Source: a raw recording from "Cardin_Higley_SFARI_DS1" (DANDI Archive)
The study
MeCP2 regulates gene expression; its loss causes Rett syndrome and its excess MECP2 duplication syndrome. The collection was made to compare large-scale neocortical activity in awake, head-fixed control, MeCP2 knock-down and MeCP2 overexpression mice.

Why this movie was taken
It is one recording of many, from a female mouse (107) in the CRISPR control group; the clip was not chosen for its content and may be uneventful. The dorsal neocortex, both hemispheres, is seen from above by widefield imaging of GCaMP (470 nm excitation), which brightens with pooled neural activity; the authors corrected for blood flow. Left: fluorescence, fixed contrast, gamma 0.7. Right: dF/F against each pixel's clip mean, -2.5% (black) to +8.5% (white), smoothed, with dim and noisy pixels damped. Midline and rear-vein changes are likely residual blood signal; mottling is noise. Each of 200 frames averages 3 raw frames (10 per s), so frames are 0.3 s apart, 0 to 59.7 s. The picture is subsampled and enlarged, may be rotated or mirrored, and is not corrected by us for motion or bleaching. Scale not recorded. No stimulus is listed. Wheel speed is 0 except about 36-44 s (2-s means 2, 27, 18, 4 cm/s); face movement is 10-33 before 36 s, 45-80 at 36-44 s, then 22-42.

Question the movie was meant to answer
Does fluorescence change across the cortex during the clip, where and when, and does any change relate in time to running or face movement?

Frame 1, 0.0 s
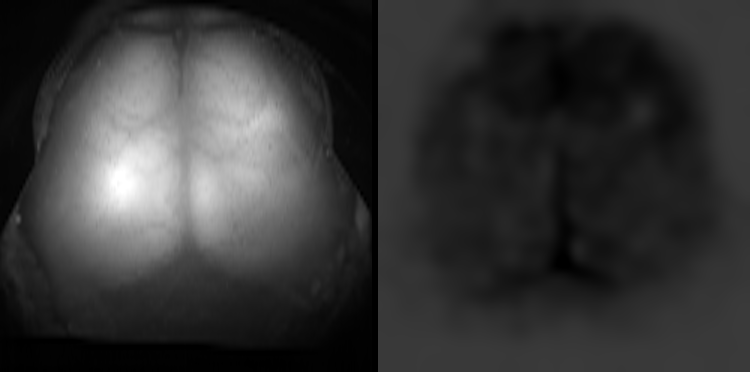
The dorsal neocortex of both hemispheres lies in view, from frontal motor areas near the olfactory bulbs back through somatosensory and retrosplenial areas to visual cortex, with the sagittal sinus along the midline and the transverse sinuses branching at the rear. When neurons fire, calcium enters and GCaMP brightens, so each patch pools the activity of many cell bodies, dendrites and axons, smoothed by the indicator's slow decay. In awake mice, other work shows that arousal and movement, through neuromodulators and motor and sensory feedback, raise activity over wide cortical areas. This control animal, with MeCP2 presumably intact, shows how a normal cortex moves between such states, including around the later run.

At the start the mouse is still and the cortex is fairly quiet: dF/F sits somewhat below its clip average across both hemispheres, lowest in the frontal areas, with no strong active focus. The faint lateral frontal spot in one hemisphere is too weak to call an event. The bright posterior patch in raw fluorescence has no counterpart in dF/F, so it probably reflects uneven indicator expression or illumination rather than firing. The dark midline and rear sinuses most likely carry residual blood signal.

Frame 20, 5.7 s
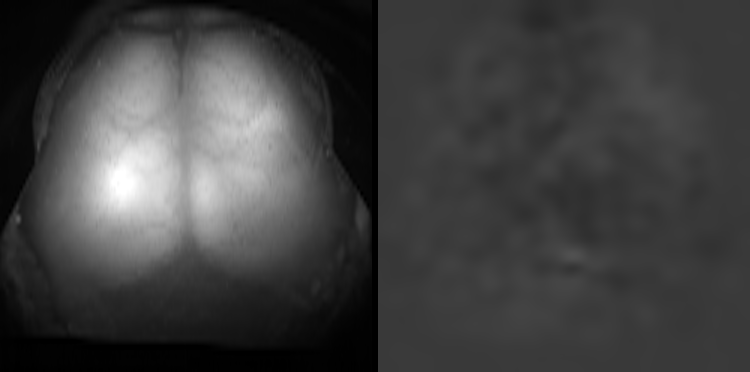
The cortex drifts up and down in the resting mouse, mostly as a whole, with frontal-lateral areas sometimes recovering ahead of the rest. dF/F in both hemispheres rises from 1-2% below the clip average at the start to near it at 3.0 s, sinks by about 1% at 3.3 and 4.8 s, and is back near average at 5.7 s. At 1.2, 2.1-2.4 and 5.4 s anterolateral cortex, probably motor and anterior somatosensory, already sits near average while retrosplenial cortex is still about 0.5-1.5% low. These swings are only about 1-2%, so the current level is one phase of a fluctuation, not a lasting activation.

Shared slow fluctuations are common in quiet wakefulness in other work, where they reflect synchronized cortical firing and drifting arousal. Here part of the swing may instead be blood volume, since the sagittal and rear sinuses are dark during the lows at 1.8 and 4.8 s. The link is loose, though: the rear sinus stays equally dark at 2.4 and 5.1 s, when much of the cortex is already recovering. The wheel is still and face movement low, so no overt movement explains the swings. The weak lateral frontal spot did not persist, which supports treating it as noise.

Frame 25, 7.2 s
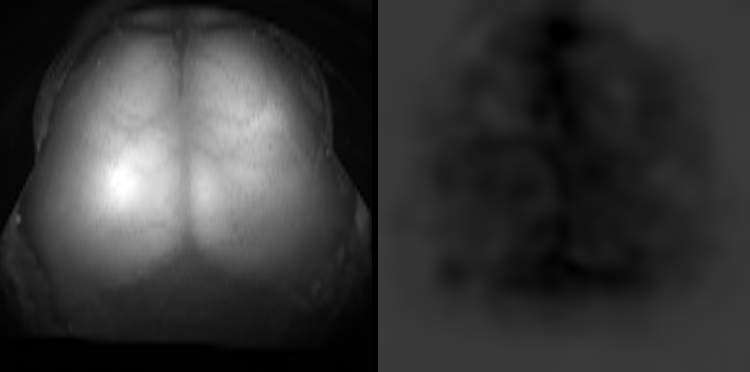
The frontal and lateral cortex briefly separates from the rest, then the whole cortex sinks to a low. After a general dip of about 1% at 6.0 s, anterolateral areas of both hemispheres, probably motor and anterior somatosensory cortex, rise together to about 0.2-0.6% above the clip average at 6.3-6.6 s, while medial and posterior areas stay 0.5-1% below. The rise fades by 6.9 s, and at 7.2 s nearly all areas lie about 1-2% below average.

The bilateral match across several frames makes noise unlikely. It suggests a small shared burst of frontal-lateral firing, perhaps coordinated through callosal or thalamic inputs; a small whisker or mouth movement is possible, but face movement averages only 13 from 6 to 8 s, near its lowest, and the wheel is still. The final drop is harder to assign: reduced firing with indicator decay would lower GCaMP broadly, but the midline and rear sinuses darken most, so residual blood signal probably contributes.

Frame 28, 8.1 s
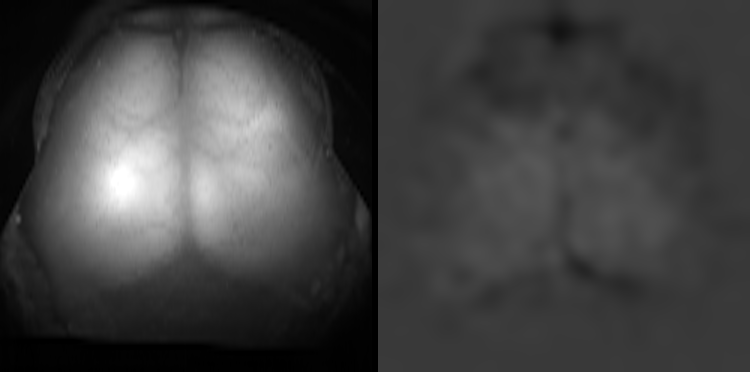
The cortex leaves its low state, and posterior and medial areas recover furthest, reversing the earlier frontal-lateral bias. The dip deepens slightly at 7.5 s, most in frontal cortex and along the midline. dF/F then returns close to the clip average by 7.8 s in central and posterior areas, and by 8.1 s a broad territory in both hemispheres, probably retrosplenial, parietal, visual and medial somatosensory cortex, sits 0.6-0.9% above it. Frontal and anterolateral cortex still lags slightly below average.

A rise of about 2% within 0.6 s over matching areas fits many neurons resuming firing together, perhaps through shared thalamic drive and the connections linking retrosplenial, parietal and visual cortex. Bulk blood-volume changes are usually slower, but the sinuses recover at the same time, so residual blood signal could add to the swing. The frontal-posterior difference is harder to explain by one uniform artefact. The wheel is still, but face movement steps from 13 to 33 around 8 s, its highest resting value, so a small facial movement or arousal shift may accompany the posterior rise; in other work, even brief whisker twitches are accompanied by cholinergic and noradrenergic activity across dorsal cortex (PMC10238096).

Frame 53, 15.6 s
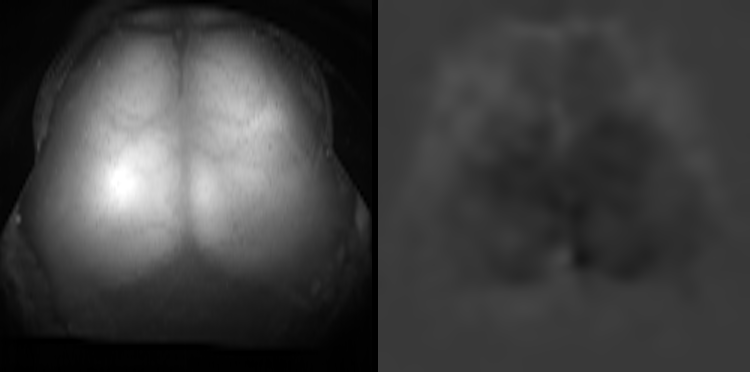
A brief pulse crosses almost the whole resting cortex at 9.6 s, and frontal-lateral and posterior-medial areas then keep trading places. The posterior rise fades by 9.3 s. One frame later central, retrosplenial and visual cortex jump to about 1% above the clip average in both hemispheres, while anterolateral cortex only reaches average, and the pulse is over by 10.2 s. At 13.2 s anterolateral areas, probably motor and anterior somatosensory, sit slightly above average while medial and posterior cortex is 0.5-1% low. By 13.5-14.4 s this has flipped, and at 15.6 s it flips back, with limb, retrosplenial and visual territory up to 1% below average.

The rear sinus brightens at the same moment as the pulse, to about 4%, so part of it may be blood signal. Face movement averages 33 from 8 to 10 s, its highest resting value, so a small movement or arousal shift may have driven the pulse; the 2-s mean cannot place it. The bilateral match of the later alternation suggests two cortical networks whose firing is only loosely coupled, perhaps through different thalamic inputs. The wheel is still, and no recorded movement is matched to that alternation.

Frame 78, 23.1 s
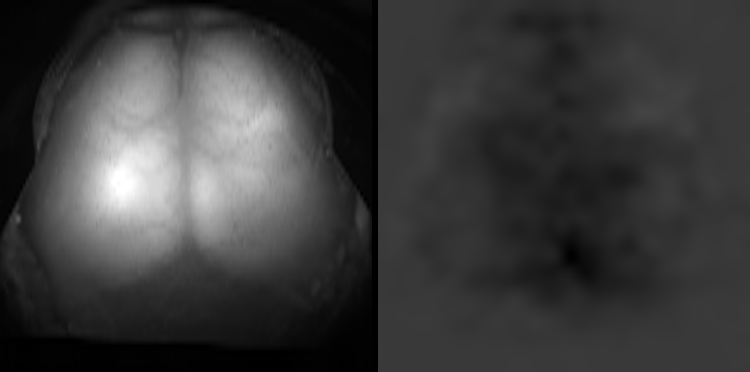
The resting cortex keeps fluctuating around a slightly low level, with one clear but brief central-posterior rise. dF/F falls about 1% below the clip average over both hemispheres at 16.8 s, returns close to average at 18.0 s, and sinks again by 20.7 s with frontal cortex among the lowest areas. It then rebounds by about 2% in 0.6 s: at 21.3 s limb somatosensory cortex reaches about 1% above average in both hemispheres, with visual and retrosplenial cortex near 0.4% and anterolateral cortex lagging below average. By 22.2 s the cortex is about 0.5-1% low again. At 23.1 s anterolateral cortex is near average while limb and retrosplenial territory remains about 1% low, much like the 15.6 s pattern.

Shared changes in firing, perhaps as arousal drifts, could produce these swings. Values below average mean less signal than in the clip as a whole, not silent neurons. The rear sinus junction is strongly dark at 18.0 s even though the cortex has recovered, so residual blood signal there does not simply track the cortical signal, though it may still contribute to the broad dips. The wheel is still and face movement low, so no recorded movement explains the swings.

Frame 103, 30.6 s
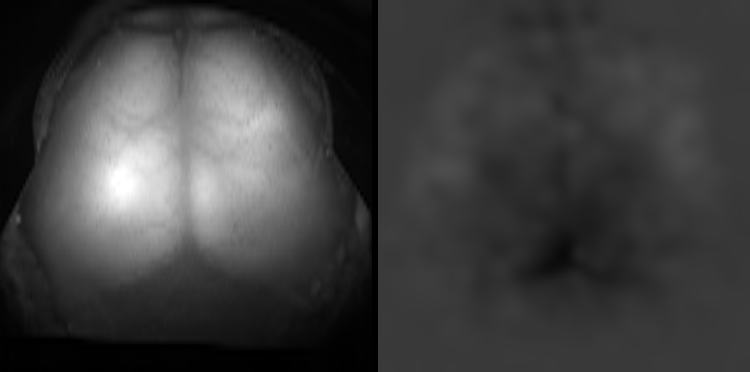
The resting cortex swings around its average without settling into an active state, and its posterior-medial areas briefly lead before frontal-lateral areas take over. dF/F over both hemispheres climbs to about 0.5-1% above the clip average at 24.3 s, with frontal-lateral edges lagging. It is near average at 25.5 s, falls to a low of 1-1.8% below at 27.9 s, and recovers by 29.4 s. At 29.7 s retrosplenial, limb and visual cortex reach about 0.7-1.2% above average while anterolateral frontal cortex is slightly low. The whole cortex dips at 30.3 s, and at 30.6 s the bias has reversed: lateral and anterolateral cortex sits about 0.3-0.4% above average in both hemispheres while retrosplenial cortex is about 1% low.

Shared rises and falls in firing, plus loose coupling between the two territories, could explain these swings, but the low phase needs caution. The rear sinus junction drops below -2.5% and stays there from 27.3 to 28.2 s, with the midline darkening too. A venous change this strong is probably residual blood signal, and it may pull down neighbouring retrosplenial and visual cortex. The wheel remains still and face movement low, so no recorded movement explains the swings.

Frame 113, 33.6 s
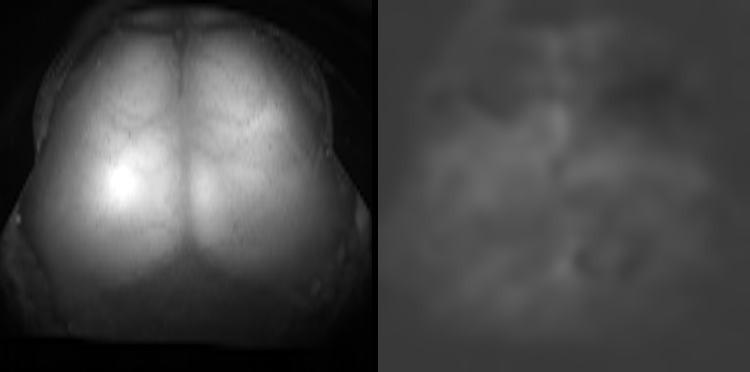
Activity in the resting cortex appears to sweep from front to back, in a stronger version of the earlier alternation. Anterolateral cortex of both hemispheres, probably motor and anterior somatosensory, peaks at 31.2 s at about 0.7-1.2% above the clip average, more on one side, while posterior cortex is low. By 31.5 s limb, retrosplenial and visual areas have risen, and at 31.8 s they are 0.5-1.2% high while frontal cortex has already turned negative. Frontal-lateral cortex falls to its low of about 1.2-1.7% below average at 32.4 s, deepest on one side. The low reaches central and lateral somatosensory cortex by 32.7 s and retrosplenial cortex at 33.0 s as the frontal edges recover. At 33.6 s limb somatosensory cortex leads a new rise, 1.3-1.9% above average, with retrosplenial and visual cortex near 1%.

The peak and the trough both reach posterior areas about 0.3-0.6 s after frontal ones, so this episode looks like one fluctuation travelling backward, perhaps relayed through corticocortical or thalamic connections. The sinuses do not follow the same sequence, so residual blood signal is a poor sole explanation. The wheel is still and face movement low, so no recorded movement explains it.

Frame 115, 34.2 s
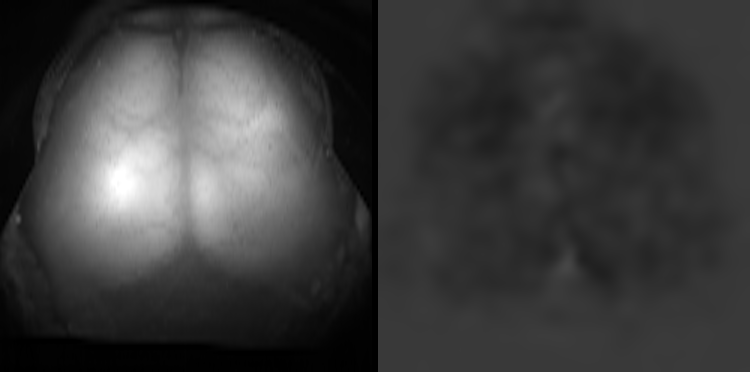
The central and posterior activation collapses within 0.6 s, leaving both hemispheres in a shared low state. Limb somatosensory cortex, 1.3-1.9% above the clip average at 33.6 s, and retrosplenial and visual cortex, near 1%, all lose about 1-1.4% by 33.9 s. Only a weak band across medial somatosensory-parietal cortex stays above average, because it started higher. By 34.2 s that band has gone and nearly all areas sit 0.5-0.9% below average, slightly lowest in anterolateral cortex, probably motor and anterior somatosensory. The one-sided frontal low has become bilateral.

Many neurons probably stopped firing together, letting calcium and GCaMP signal decay, perhaps as shared thalamic or neuromodulatory drive dropped. The areas dim together rather than in sequence, so this fall does not repeat the front-to-back sweep, which may not be a fixed route. At the rear sinus junction, paired bright and dark edges swap sides between frames, probably residual blood signal, which could add to the broad drop. The wheel is still and face movement low, so running has not yet influenced the cortex.

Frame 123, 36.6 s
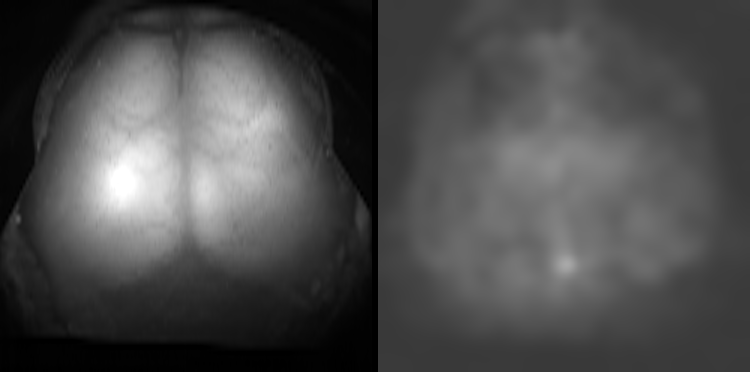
The cortex leaves its resting fluctuations and activates broadly at about the time the mouse begins to move. The low deepens to about 1% at 34.5 s, then lifts gradually to 0.2-0.4% above the clip average at 35.7 s and slips back to average at 36.0 s. Limb, medial and posterior areas are 0.3-0.9% up at 36.3 s. By 36.6 s limb, retrosplenial and visual cortex in both hemispheres have jumped to about 2-2.7%, more than in any earlier swing. A band across medial cortex, probably limb and trunk somatosensory with adjoining motor areas, is strongest, while lateral and medial frontal areas reach 1.2-1.5% and anterolateral frontal cortex lags at 0.7%.

The jump coincides with rising face movement and the first slow wheel motion. Arousal-related neuromodulators, motor commands and sensory feedback probably recruit many neurons together. The slow climb stalls at 36.0 s, so it looks more like another resting recovery than a continuous ramp into movement, although the 2-s wheel averages cannot settle the order. The bright rear sinus junction and glow behind the cortex suggest that residual blood signal or scattered light adds to the rise.

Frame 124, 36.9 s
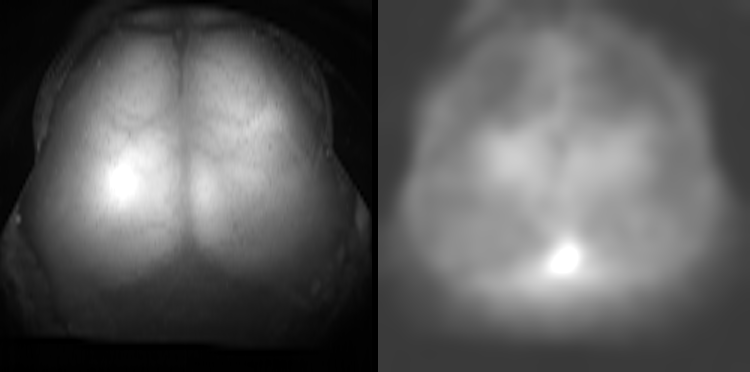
The cortex's activation steepens at movement onset and resolves into a matched pair of active areas. In both hemispheres, the band seen at 36.6 s sharpens within 0.3 s into patches beside the midline, probably limb and trunk somatosensory cortex with adjoining motor cortex, rising from about 2.5% to 5-5.6% above the clip average. Retrosplenial cortex is almost as high, near 5%, most other cortex reaches about 3-4%, and anterolateral frontal areas still lag near 2%.

Limb motor commands and feedback from the moving body probably drive these patches, on top of a wider arousal-related rise in firing. Their bilateral match and separation by a dimmer midline make a vascular cause unlikely for them. The uniform part is less certain: the rear sinus junction exceeds 8.5%, and the glow spreads along the transverse sinuses and beyond the cortex, so residual blood signal or scattered light probably inflates retrosplenial and other posterior values. In other work, widefield signals from mice expressing only GFP, which does not report calcium, also change at locomotion onset through blood absorption (PMC12119086). The timing fits rising face movement and the start of slow wheel motion, though the 2-s means cannot show which came first.

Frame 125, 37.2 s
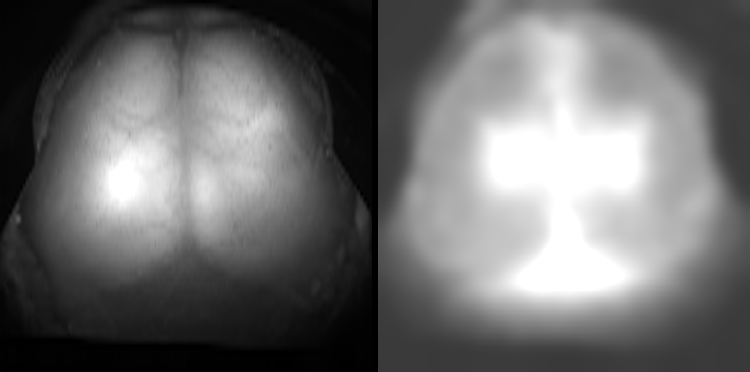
The cortex's movement-related activation surges again, with limb and trunk areas still leading. Within 0.3 s the paired patches, probably limb and trunk somatosensory cortex with adjoining motor cortex, climb from about 5-5.6% to beyond the 8.5% display limit, keeping matched lateral borders in both hemispheres. Medial frontal cortex, probably secondary motor and cingulate, reaches roughly 6-7%, most other areas about 5-6%, and anterolateral frontal cortex rises to about 4.5% but is lowest.

Motor commands and feedback from the limbs probably drive more neurons here, with calcium building up in GCaMP faster than it clears, while arousal-related input lifts the rest. In other work, spontaneous walking also begins with a widespread rise across dorsal cortex (PMC10120783).

The dimmer midline gap is lost in saturation, so that argument against a vascular share weakens; the matched lateral borders still support firing. The rear sinus signal widens and joins the midline, so retrosplenial and posterior visual values probably include residual blood signal.

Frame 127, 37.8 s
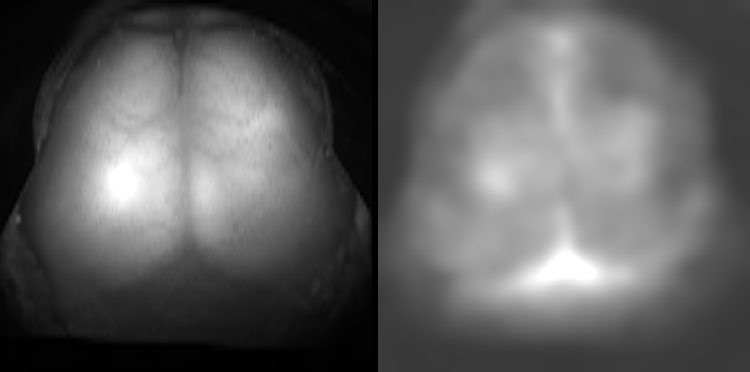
The limb-area activation proves to be a brief burst that fades while the cortex stays raised. By 37.5 s the saturated territory has shrunk to two cores, probably limb and trunk somatosensory cortex, with a dimmer gap between them again, restoring support for paired cortical firing over a midline vascular source. By 37.8 s these areas have fallen from above 8.5% to about 5-6%, with a compact focus near 7% in one hemisphere and a broader patch in the other. Most other cortex drops from about 4-7% to 2.5-5%, with retrosplenial and visual cortex at the upper end.

Neurons probably fired most strongly around the start of movement, then eased as calcium cleared. The wheel averages only 2 cm/s until 38 s, so the burst precedes the fastest running and does not simply follow speed. The one-sided focus overlaps the brightest raw fluorescence, so signal quality may make it stand out. The rear sinus narrows but stays saturated, suggesting a separate residual blood signal.

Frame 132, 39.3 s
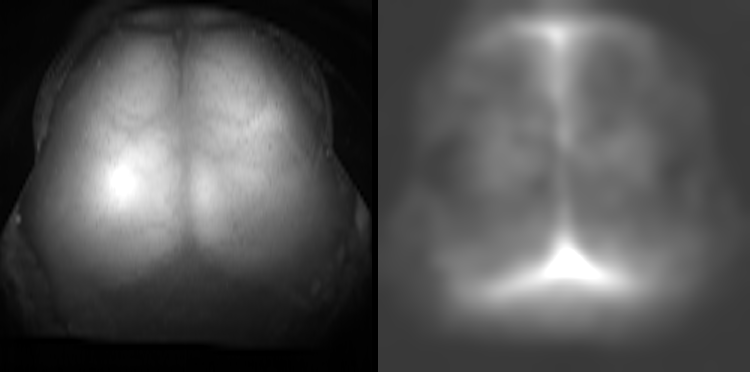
The cortex eases back toward its average even as the mouse runs fastest, so the activation marks the start of movement more than running speed. Limb and trunk somatosensory areas keep fading in both hemispheres, from about 5% at 38.1 s to 3.8% at 39.0 s, then faster to about 2.6% at 39.3 s. Visual and retrosplenial cortex holds near 4.5% until 38.4 s before falling to about 2.5%, while lateral and anterolateral cortex drops from 2-2.5% to 1-1.7%. The limb patches stay about 0.5% above the cortex in front of and behind them. The one-sided focus dissolves into its wider patch by 38.4 s, so it was short-lived.

Neurons probably fire less after the onset burst, through adaptation or inhibition, while continuing limb feedback may sustain the remaining patches. In other work, the cortex-wide rise also shrinks once walking becomes steady, leaving somatosensory areas highest (PMC10120783). The wheel averages 27 cm/s from 38 to 40 s, and face movement stays high.

The rear sinus signal widens again to 38.7 s, and the frontal venous edge peaks at 38.7-39.0 s, about 1.5-2 s after the cortex did. This delay suggests a vascular response to running left by imperfect blood correction, which could also distort the cortical decline.

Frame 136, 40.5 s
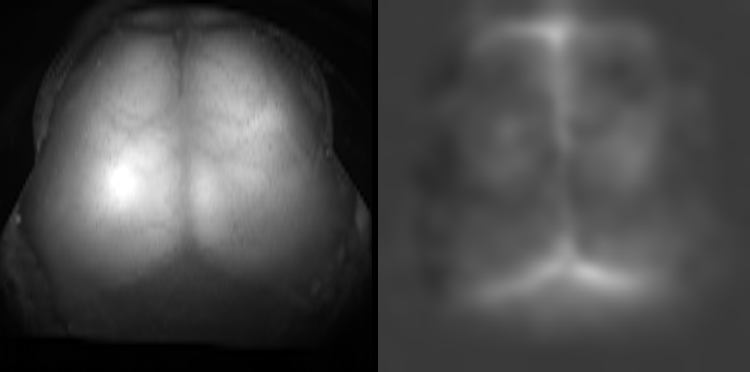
Limb and trunk somatosensory areas stay modestly active during the run while the rest of the cortex settles toward its average, so the large onset burst has given way to a weak, localized response. The paired patches stand about 0.8% above neighbouring cortex at 39.6 s, dim to little above it by 40.2 s, and return to 1.3% and 2.0% above the clip average in the two hemispheres at 40.5 s. Medial frontal, visual and retrosplenial cortex eases from about 1.7% to 1.2-1.4%, anterolateral cortex stays near 0.6-0.8%, and the lateral edge of one hemisphere falls just below average. Stepping feedback and motor commands probably keep some limb-area neurons firing while the shared arousal-related drive wanes; the patch fluctuations are too small to link to individual strides.

The rear sinus junction shrinks slowly but stays bright through 40.2 s, then drops from nearly 8% to about 4% by 40.5 s without a matching cortical fall. The brain shows no sideways shift large enough to cause this, so a rapid change in venous blood signal or in its correction is more likely. Posterior values next to the sinus therefore need caution.

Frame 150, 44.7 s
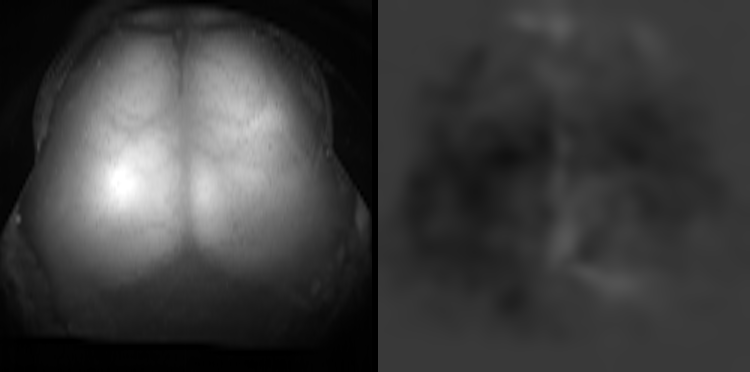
The cortex gives one more limb-area response during the run, then a frontal one as the mouse slows, and finally drops into a shared low. Around 41.7-42.0 s the paired patches, probably limb and trunk somatosensory cortex, rebound to about 3% in both hemispheres, with most other areas at 1-2.5%. They fade and no longer stand out at 43.2 s, when one hemisphere's lateral cortex is below average while the other stays 1-2% above. At 43.5-43.8 s frontal cortex rises on both sides, to about 2-3% and more on the higher side, and becomes the most active territory. Activity then collapses: limb cortex is near average at 44.1 s, frontal areas at 44.4 s, and by 44.7 s central and lateral cortex is 0.7-1.2% low.

From 42 to 44 s the wheel slows to 4 cm/s but face movement averages 80, its highest, so the frontal rise may reflect orofacial movement or stopping-related motor commands; the 2-s means cannot separate these. Loss of stepping feedback and waning arousal drive probably reduce firing afterward, although residual hemodynamics could contribute. The rear sinus flickers by several percent from frame to frame during the run, then fades toward average as it ends, consistent with residual blood signal.

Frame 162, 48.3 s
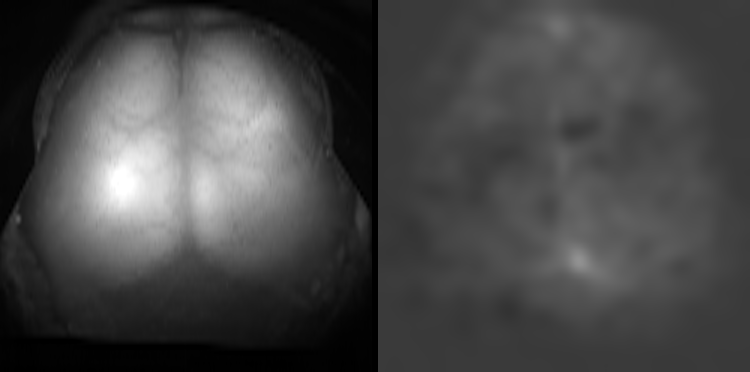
The post-run low deepens and persists in limb and somatosensory areas for more than 2 s, then lifts abruptly. At 45.3 s central cortex of both hemispheres, probably including the limb and trunk areas active during running, sits 1.5-1.8% below the clip average, with lateral and visual cortex 0.5-1.2% low and frontal cortex near average. The low is a matched central band by 45.9 s and limb cortex is still about 1.1% down at 47.1 s, longer than any resting low in this clip. It then climbs to near average at 47.4-47.7 s and about 0.7% above by 48.0 s. At 48.3 s most cortex is about 1% above average, with parts of the central band lagging.

Losing stepping feedback, perhaps with lingering inhibition, could quiet the limb areas most. A delayed blood-volume response left by imperfect correction could also darken them. The wheel is still but face movement stays above 30, so remaining arousal may help keep frontal cortex up and bring the wider cortex back. The rear sinus flips between bright and dark from 45.3 to 48.3 s while the limb low holds steady, suggesting residual blood signal separate from the cortical signal.

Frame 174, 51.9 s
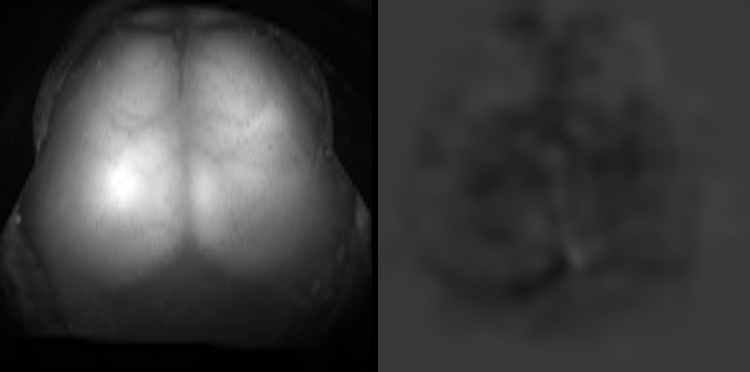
The cortex returns to resting-type fluctuation after the post-run recovery, with limb-area activity still prone to dip and the whole cortex ending in a shared low. From 48.6 s a patch in one hemisphere, probably limb somatosensory cortex, sinks first, and by 49.2 s matching limb patches in both hemispheres are 0.8-1.0% below the clip average while frontal cortex stays about 0.5% above. The patches recover within one frame, to near average at 49.5 s, and limb and lateral cortex hovers there through 51.3 s while frontal cortex stays about 0.5% high. By 51.9 s limb and parietal-visual territory of both hemispheres is 0.6-0.9% below average, with anterolateral frontal cortex least affected.

The brief limb dip resembles the post-run low in place and bilateral shape, so it may be a remnant of that quieting, but ordinary resting fluctuation could equally produce it. The final low probably reflects a shared drop in firing, although the frontal midline and one rear sinus edge also darken, so residual blood signal may contribute. The wheel is still and face movement, now 35-42, is above most earlier resting values, so lingering arousal may hold frontal cortex up.

